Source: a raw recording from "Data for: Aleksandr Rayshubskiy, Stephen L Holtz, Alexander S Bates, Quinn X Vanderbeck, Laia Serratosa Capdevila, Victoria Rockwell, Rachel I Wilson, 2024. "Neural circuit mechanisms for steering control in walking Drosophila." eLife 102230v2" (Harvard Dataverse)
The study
The authors investigate neural circuits for steering in walking Drosophila. This part of the deposit holds 177 two-photon trials of the central complex from four experimental and four control flies.

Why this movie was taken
It is one trial of that collection (experimental fly 19, trial 2), apparently made to compare puff trials in flies with and without a P-EN1 driver for P2X2; it was not chosen for its content. File labels suggest GCaMP6f in E-PG compass neurons and the ATP-gated channel P2X2 in P-EN1 neurons; this is inferred, as is tethering on a ball. Top: green is channel 1 (inferred GCaMP6f, brighter when calcium rises); magenta is the red detector, source unknown. Bottom: green dF/F of the same field, black-red-yellow-white for 0 to 2.7, relative to each pixel's 20th percentile. Inferred pump puffs (presumably ATP; dose and site unrecorded) at 5.8, 15.4, 27.8, 41.9 and 57.2 s. 250 frames, 0.242 s each, 0 to 60.5 s. Each frame averages 3 volumes of 16 planes, so depths overlap; smoothed, no motion correction, so brain movement can alter dF/F. Neuropil unnamed (possibly ellipsoid body, oblique); scale and orientation unknown; walking not shown.

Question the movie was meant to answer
Does the pattern of green signal across the field change over the trial, where and when, and does any change relate to the puff times?

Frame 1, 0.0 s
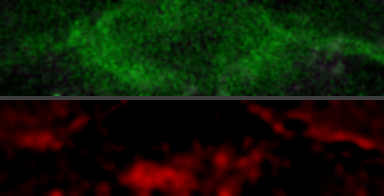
The E-PG neurons, whose calcium GCaMP6f probably reports here, are the fly's compass. In other work, each occupies a wedge of the ring-shaped ellipsoid body and sends an axon to the protocerebral bridge; recurrent excitation and broad inhibition confine activity to one bump, whose position follows heading. P-EN1 neurons receive compass input in the bridge and project back to the ellipsoid body shifted by about a wedge, so when the fly turns they push the bump around. If P-EN1 cells here carry P2X2, ATP should open this cation channel and depolarise them, and the E-PGs should answer a moment later with a bump that jumps or re-forms elsewhere. Flies lack P2X receptors of their own, so controls test for effects of the puff itself.

Nearly six seconds before the first puff, the neuropil is in a quiet or weakly active state. Its broad, dim-centred arch fits an obliquely viewed ellipsoid body, and calcium is modestly raised along one stretch of the margin, while the opposite side sits near baseline. That could be a weak bump, though a single frame cannot establish it. The raised strips along the flanking processes follow their edges, so slight brain displacement could produce them.

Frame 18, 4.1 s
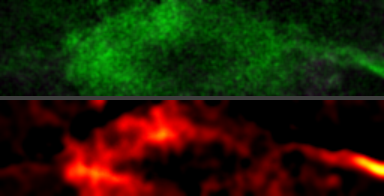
The compass network is already active on its own, since everything here precedes the first puff. E-PG calcium rises within 0.7 s on the flank of the ring beside the long lateral process, fades by 1.9 s and returns there at 2.7 s. By 3.4 s it has dropped on that flank and peaks on the near margin of the opposite one, which supports the earlier reading of a weak bump. Such a shift is what a turning fly's P-EN neurons would probably produce, but walking is not shown, and an unanchored bump can also drift.

At 4.1 s calcium is high along that opposite flank and part of the far arc, with two peaks, so activity has probably moved on around the ring and broadened. Some of this pattern is suspect: the lateral process has shifted, so its very high dF/F, and perhaps part of the arc's, may reflect brain movement. Later puff responses must exceed this spontaneous wandering.

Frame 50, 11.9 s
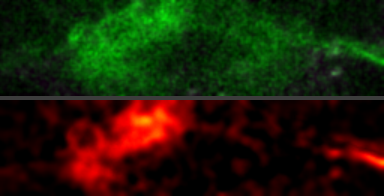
The compass network probably received its first imposed input here. By 5.8 s, as the puff arrives, E-PG calcium has consolidated into one strong bump on the far arc. By 6.3 s that bump stretches down the flank opposite the lateral process; by 6.6 s a separate focus has begun across the dim centre, and at 6.8 s, a second after the puff, it is strong on the near margin of the lateral-process flank, while the far arc keeps about half its signal. P-EN1 neurons opened by ATP could drive E-PGs at the new site, with broad inhibition weakening the original one. Its breadth and clear rise in raw fluorescence argue against brain movement, but this flank was also active before any puff, and the first step, down the opposite flank, looks like ordinary wandering, so one trial cannot exclude a spontaneous shift or puff artefact.

The new site does not hold. By 8.0 s it is near baseline and the far-arc bump is back to its pre-puff strength, perhaps from released inhibition or turning. The bump then spreads toward the opposite flank by 9.2 s, returns to the arc at about 10.2 s, and at 10.9 s moves almost wholly onto that flank, as strongly as the imposed focus, before regrouping on the far arc by 11.9 s. This unpuffed sway is what P-EN input during turns would probably produce.

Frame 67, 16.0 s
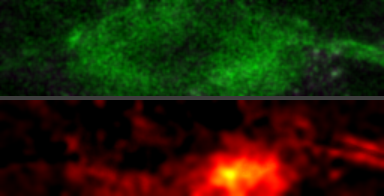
The compass bump is probably displaced by the second puff, to the same place as after the first. Until then, one bump dominates the far arc: E-PG calcium climbs to a strong peak by 12.6 s and stays high to 14.1 s, consistent with recurrent excitation. It spreads toward the flank opposite the lateral process at 14.6 s and is already weakening at 15.3 s, just before the puff.

By 16.0 s, about 0.6 s after it, the far arc is near baseline and strong calcium fills the near margin of the lateral-process flank. P-EN1 drive there, with inhibition silencing the old site, would explain this more complete switch. The repeat strengthens the puff link, though the earlier weakening and possible turning leave a spontaneous move open.

The lateral process also brightens and fades with the far-arc bump, so its signal may be partly real axonal calcium rather than movement alone, as I stressed earlier.

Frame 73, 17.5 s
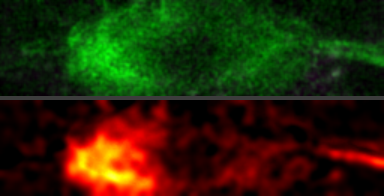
The compass network keeps the new bump only briefly, then passes activity around the near side of the ring. E-PG calcium on the lateral-process flank goes on rising to a peak at 16.5 s, about 1.1 s after the puff. A second focus is then growing on the opposite near margin; it overtakes the first by 17.0 s and spreads up that flank by 17.5 s, leaving the old site only weakly raised.

With two foci linked by weaker signal, this looks more like a handover than a smooth glide, though slow GCaMP6f decay exaggerates the overlap and the near edge is cropped. Mutual inhibition would then restore a single bump. Lingering P-EN1 drive or a compensatory turn could cause the move, but a similar crossing happened before any puff, at 2.7 to 3.4 s, so this second step need not be imposed. Brain movement might sharpen the rim, but not explain the broad rise in raw fluorescence.

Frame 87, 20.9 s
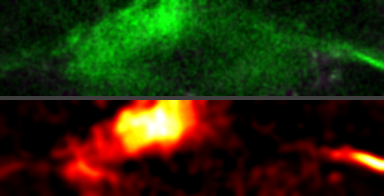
The compass network returns its activity to the far arc, where it stood before the second puff. As E-PG calcium wanes on the flank opposite the lateral process, a patch of the far arc rises by 18.0 s. The two sites coexist at 18.7 s, then the far arc surges by 19.2 s, about 3.8 s after the puff, while the flank falls: slow build-up, then rapid takeover, as recurrent excitation with broad inhibition would produce. Activity spreads back down the flank at 19.7 to 20.4 s, but concentrates on the arc again by 20.9 s.

The first puff was also followed by a return, though sooner. In other work, flies whose compass is displaced turn to restore their heading relative to a goal; such a turn could explain this return, but walking is unseen and spontaneous drift remains possible.

The lateral process brightens before the arc peaks and shifts position, so movement still contaminates its signal.

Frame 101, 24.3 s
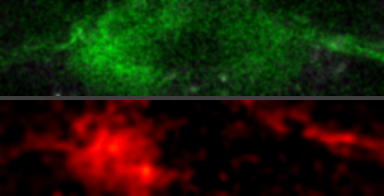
The compass network holds one bump for about two seconds, then moves it without a puff: this starts some 8 s after the second puff and 4 s before the next. From 20.9 to 23.1 s E-PG calcium stays high on the far arc while the residual activity on the flank opposite the lateral process fades, as broad inhibition would trim a bump to one site. By 23.8 s the bump has extended down that flank, still joined to the arc, and by 24.3 s it is weaker and spread over the flank and near margin, with the arc almost silent.

This looks like a slide through neighbouring wedges, as P-EN input during a turn could produce, whereas after both puffs a focus appeared across the dim centre. That contrast modestly strengthens the puff link.

The flanking processes shift at 23.8 to 24.3 s, so the brain moved, perhaps exaggerating the abrupt dimming. Raw fluorescence also redistributes broadly, favouring a real move.

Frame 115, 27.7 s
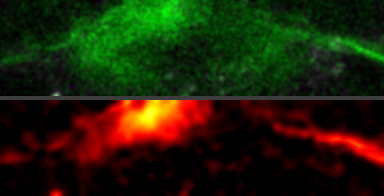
The compass network loses most of its bump, rebuilds it, and slides it back to the far arc, all before the third puff. E-PG calcium falls sharply by 24.8 s, leaving a small residue near the margin, and stays low and diffuse along the flank opposite the lateral process and the adjoining arc through 26.0 s. In other work, bump amplitude falls when flies slow or stop, so reduced walking could explain this lull; tissue shift, with edges of the processes raised in dF/F, may exaggerate it.

By 26.5 s one compact bump has re-formed on that flank, as recurrent excitation with broad inhibition would produce. It stretches onto the arc at 27.2 s and peaks there by 27.7 s, with the flank fading: a slide through neighbouring wedges, probably P-EN-driven during a turn, reversing the earlier unpuffed move.

The strong far-arc bump just before the puff, still building rather than weakening as before the second, gives a cleaner test of displacement.

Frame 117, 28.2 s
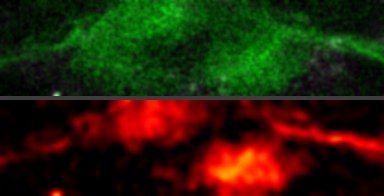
The third puff appears to make the compass bump jump, and this is the cleanest case so far. At 27.9 s, within about 0.1 s of the puff, E-PG calcium still peaks on the far arc and the near margin of the lateral-process flank is barely above baseline. One frame later, at 28.2 s, that margin holds a strong, broad focus and the far arc has lost much of its signal, with the dim centre between them staying quiet. ATP-opened P-EN1 neurons exciting E-PGs at the new site, with broad inhibition cutting the old one, would explain both; the residue may be ongoing firing or slow GCaMP6f decay.

The old bump was strong until the puff, so prior weakening is not needed. The lateral process shifts slightly, but raw fluorescence rises across the whole flank. Three puffs have now led to the same site, though always from the far arc, so a fixed target and a fixed offset remain indistinguishable. A puff artefact still needs the controls.

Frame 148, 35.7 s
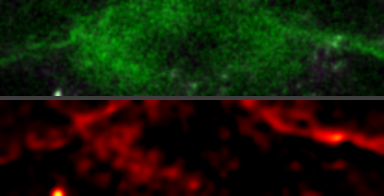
The compass network completes the switch, holds the imposed bump longer than before, loses it, then re-forms it at nearly the same place without a puff. E-PG calcium on the lateral-process flank peaks by 28.8 s, 1 s after the puff, and is still high at 29.4 s, with the old far-arc bump gone: one winner, as broad inhibition would enforce. The bump lingers at 30.6 s, shifted away from the near margin, and is weak from 31.1 to 32.1 s. Slower walking could explain that lull, but a small bright spot beyond the opposite flank also nearly vanishes at 32.1 s, so brain movement probably contributes at its end.

By 32.8 s, 5 s after the puff, that flank is strongly active again, about as strongly as after the first two puffs though centred farther from the near margin. Residual P-EN1 drive, a turn or recurrent rebuilding of the bump could each do this, and it shows that strong activity on this flank need not follow a puff immediately. The bump then slides up the flank and across the far arc, spanning both at 33.3 s, gathering on the arc by 35.0 s and nearly gone by 35.7 s, with a faint residue on the opposite flank. This suggests passage through neighbouring wedges, perhaps P-EN-driven during a turn. After the second puff activity returned around the near side, so the puff's first effect repeats while the return route and timing vary.

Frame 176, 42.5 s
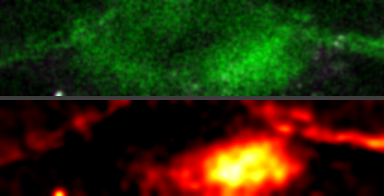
The fourth puff probably drives the compass to the same place as before, this time from a different starting position. E-PG calcium is low and diffuse through 36.9 s; a bump then re-forms on the far arc by 37.9 s and surges to a peak at about 39.7 s, as recurrent excitation would produce. It weakens from 40.1 s and by 41.3 s, still unpuffed, has moved down the flank opposite the lateral process, leaving the arc nearly silent; there it fades to a weak residue as the puff arrives.

By 42.3 s, 0.4 s after the puff, calcium is rising on the lateral-process flank, and at 42.5 s the opposite flank is silent and the near margin of the lateral-process flank is near the top of the scale, too broad and bright for brain movement alone. Reaching this site from another wedge favours a fixed target, perhaps where ATP drives P-EN1 neurons most strongly, over a fixed offset. However, the bump was already moving and a weak tail runs along the near margin, so a rapid, turn-driven slide could have contributed.

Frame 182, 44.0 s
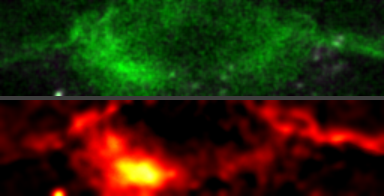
The compass network holds the imposed bump for about a second, then begins handing activity around the near side of the ring to the opposite flank. E-PG calcium on the lateral-process flank peaks at 43.0 s, 1.1 s after the puff, while the weak near-margin tail retracts. By 43.5 s a second focus grows on the opposite near margin, joined to the first by raised signal; by 43.7 s it leads, and by 44.0 s activity reaches up that flank as the imposed site fades. The small bright spot beyond the flank stays steady, so brain movement explains little of this.

The sequence and timing closely match those after the second puff, making a puff-linked second step more plausible. Waning P-EN1 drive could release the site, with recurrent excitation and inhibition favouring the rival. The bump also regains roughly its pre-puff flank, as a corrective turn would produce, but walking is unseen.

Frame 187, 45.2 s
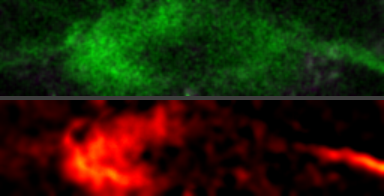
The compass network has not finished its handover: the site imposed by the puff briefly regains activity before the bump settles opposite. At 44.2 s, 2.3 s after the puff, E-PG calcium falls sharply at the opposite near margin and rises again on the lateral-process flank. By 44.5 s that flank is slightly stronger, with weaker signal joining the two. A fresh rise cannot be slow GCaMP6f decay. Lingering P-EN1 drive could keep the competition nearly balanced, or a quick turn and counter-turn could swing the bump around the near side.

The opposite margin retakes activity by 44.7 s as the imposed site fades, then the bump broadens up that flank and reaches the far arc by 45.2 s, probably a slide through neighbouring wedges. The bright spot beyond the flank is steady through the reversal but vanishes by 44.9 s, so brain movement may exaggerate the later spread, although raw fluorescence also rises broadly there.

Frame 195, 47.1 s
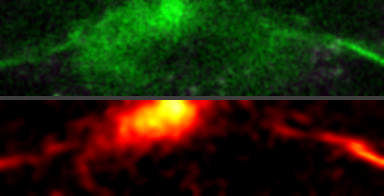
The compass network now carries its bump smoothly from the flank opposite the lateral process to the far arc, the clearest slide so far. At 45.4 s E-PG calcium strengthens along a continuous band from that flank to the arc. The near margin has emptied by 45.9 s, and the peak then advances while the flank fades behind it. The arc stays level through 46.4 s, then gathers into a compact, strong bump by 47.1 s, 5.2 s after the puff. P-EN input during a turn would probably recruit successive wedges this way, with recurrent excitation and broad inhibition sharpening the result.

The route repeats that after the second puff. It ends later relative to the puff mainly because the imposed site regained activity first; the slide itself is no slower, with most of the signal on the arc within about a second of leaving the near margin. The bump has passed the flank it held just before the puff, which weakens my suggestion of a corrective turn to that heading; a longer-held goal or spontaneous drift remains possible. The flanking processes shift, but raw fluorescence redistributes broadly, so movement alone cannot explain the slide.

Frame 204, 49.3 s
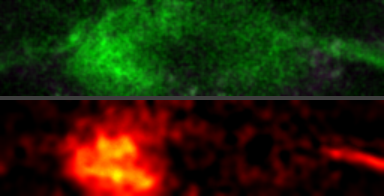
The compass network reverses the slide it has just completed, carrying its bump from the far arc back down the flank opposite the lateral process. This begins over 5 s after the fourth puff and ends about 8 s before the next, so it looks spontaneous or turn-driven. The move is slow at first: from 47.1 to 48.4 s the E-PG peak creeps along the arc and loses more than half its strength. The arc rebounds briefly at 48.8 s, then by 49.1 s calcium surges on the flank, and by 49.3 s it reaches that flank's near margin, with the arc weak. A faster turn, with stronger P-EN drive, could explain both the acceleration and the recovery in amplitude.

No separate focus appears across the dim centre, unlike after most puffs. The brief stay on the arc also weakens my suggestion of a longer-held goal there. The lateral process fades with the arc signal, then blurs as it shifts, so movement contributes, but the flank's broad rise in raw fluorescence favours real activity.

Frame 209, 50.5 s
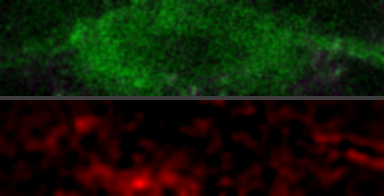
The compass network lets its bump collapse without building another in view. E-PG calcium on the flank opposite the lateral process dims only slightly by 49.6 s, then drops steeply by 49.8 s and is faint across most of the flank by 50.3 s. A drop this quick suggests E-PG firing has largely stopped, with GCaMP6f decay setting much of the pace. No other site rises as it falls, so this is not the competitive switch seen after puffs, and it comes some 8 s after the fourth.

A weak residue survives on the near margin, stretching slightly toward the midline by 50.5 s. The lull around 24.8 s also followed a slide down this flank and left a residue near the margin. Slower walking after a turn could explain both, but the bump may instead have slid partly beyond the cropped near edge, an alternative my earlier note omitted. The processes shift slightly, but raw fluorescence falls across the whole flank, so movement alone is unlikely.

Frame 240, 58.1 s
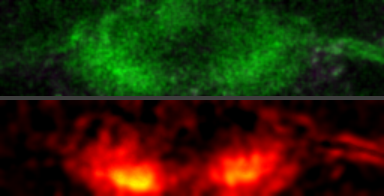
The fifth puff probably wakes a weakly active compass and leaves it with two rival bumps. After the collapse, E-PG calcium wanders, mostly at low amplitude: on the lateral-process flank at 51.8 s, briefly in a clear focus on the far arc at 53.5 s, back along the near margins around 54.2 s, then weakly on the far arc at 55.6 s and down the flank opposite the lateral process, where a moderate bump forms by 56.1 s. It weakens, but a small bump is still there at 57.3 s, as the puff arrives. Slower walking or quiet, unanchored drift could explain this.

After the puff both near margins rise together from 57.6 s, and at 58.1 s, within 0.9 s of it, strong foci fill both, joined only weakly. The lateral-process flank is recruited for the fifth time, supporting a fixed P-EN1-driven target, but the opposite focus is stronger so far. It adjoins the weak pre-puff bump, so the puff may have amplified that site, perhaps through arousal, before inhibition could choose a winner. The lateral process shifts, but raw fluorescence rises broadly at both sites.

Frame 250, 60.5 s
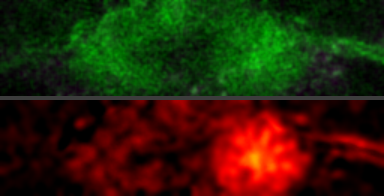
The compass network resolves the two-bump state in favour of the puff-linked site. From 58.3 s E-PG calcium on the lateral-process flank overtakes, and by 58.6 s, 1.4 s after the puff, it is near the top of the scale while the opposite focus shrinks to a weak tail, as P-EN1 drive plus broad inhibition would produce. This dominance lasts through 59.0 s. By 59.3 s that flank has halved and the opposite near margin leads, and by 59.5 s it holds the only strong focus, a handover like those after puffs two and four and nearly as strong as after four. This rival also fades, leaving both flanks low by 60.0 s, perhaps from slower walking.

From 60.3 s a broad bump re-forms on the lateral-process flank, and by 60.5 s, 3.3 s after the puff, it sits farther from the near margin; lingering drive, a turn or drift could each explain it. All five puffs were followed within about a second by activity on this flank, but it also activates at other times, so controls remain essential.

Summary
E-PG compass neurons hold heading as one bump of activity, maintained by recurrent excitation and broad inhibition; P-EN neurons shift it during turns (known from other work, PMC5440168). Here the presumed E-PG calcium signal usually formed one bump that moved without puffs: weakly between flanks at 2.7 to 3.4 s, from the far arc down the flank opposite the lateral process at 10.4 to 10.9 s, 23.1 to 24.3 s and 47.1 to 49.3 s, and from the lateral-process flank over the far arc at 32.8 to 35.0 s. It also collapsed and re-formed, as at 24.8 to 27.7 s.

After each puff, the lateral-process flank became strongly active (6.8, 16.0, 28.2, 42.5 and 58.1 s), usually while the previous site weakened. ATP-driven P-EN1 input plus inhibition would explain this. The new bump never lasted: after puff one the far arc, never fully silenced, took over again; after puffs two and four activity crossed the near side; after puff three it lingered, faded and re-formed at 32.8 s. After puff five, two foci competed, the lateral-process flank briefly won, and activity again crossed to the opposite margin.

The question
Yes, the pattern changes throughout, well beyond what brain movement explains, and part of the change follows the puffs. All five were followed within about 1 s by activity on the same flank; the average rise there, 1.9 dF/F, exceeded anything obtained by shifting the puff times along the trial (at most 1.2). The clearest case is puff three, where the far-arc bump is intact at 27.9 s, the opposite side of the ring is already strong at 28.2 s and dominates about a quarter-second later, and the brain barely moves; 16.0 and 42.5 s support it, while 6.8 and 58.1 s are less clean. Against this, the same flank was active at other times (0.7, 2.7 and 51.8 s, and strongly at 32.8 s), and later movements look spontaneous or turn-driven.

Other trials strengthen the link. In trial 30 of this fly both puffs excited the same flank within about half a second, and in experimental fly 17 four puffs did the same on the corresponding flank. Two control trials without the P-EN1 driver (flies 03 and 04, 18 puffs) showed no consistent puff-locked change. This argues against a simple puff artefact, but the control fields are framed differently, their activity is weaker and fly 03 shows no clear bump before its late brightening, so the comparison is limited. Without walking data, direct P-EN1 drive cannot be separated from turns.

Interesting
First, puffs led to one site even when the bump started on the far arc or, at 41.3 s, the opposite flank. This suggests a fixed target, perhaps where P-EN1 drive is strongest, rather than a fixed offset. Confidence is moderate; puff at many bump positions and move the pipette.

Second, activity crossed to the opposite near margin about 1.5 to 2.3 s after puffs two, four and five, with a brief reversal at 44.2 s. Waning drive may leave two sites competing, or the fly may turn. Confidence is low to moderate; align many trials to puffs, record walking and vary ATP dose.

Third, the bump nearly vanished around 24.8, 36 and 50.3 s, each time after activity moved onto the flank opposite the lateral process. Slower walking could reduce E-PG drive, but the bump may have left the cropped field. Confidence is low; image the whole ring and bridge with walking speed and motion correction.

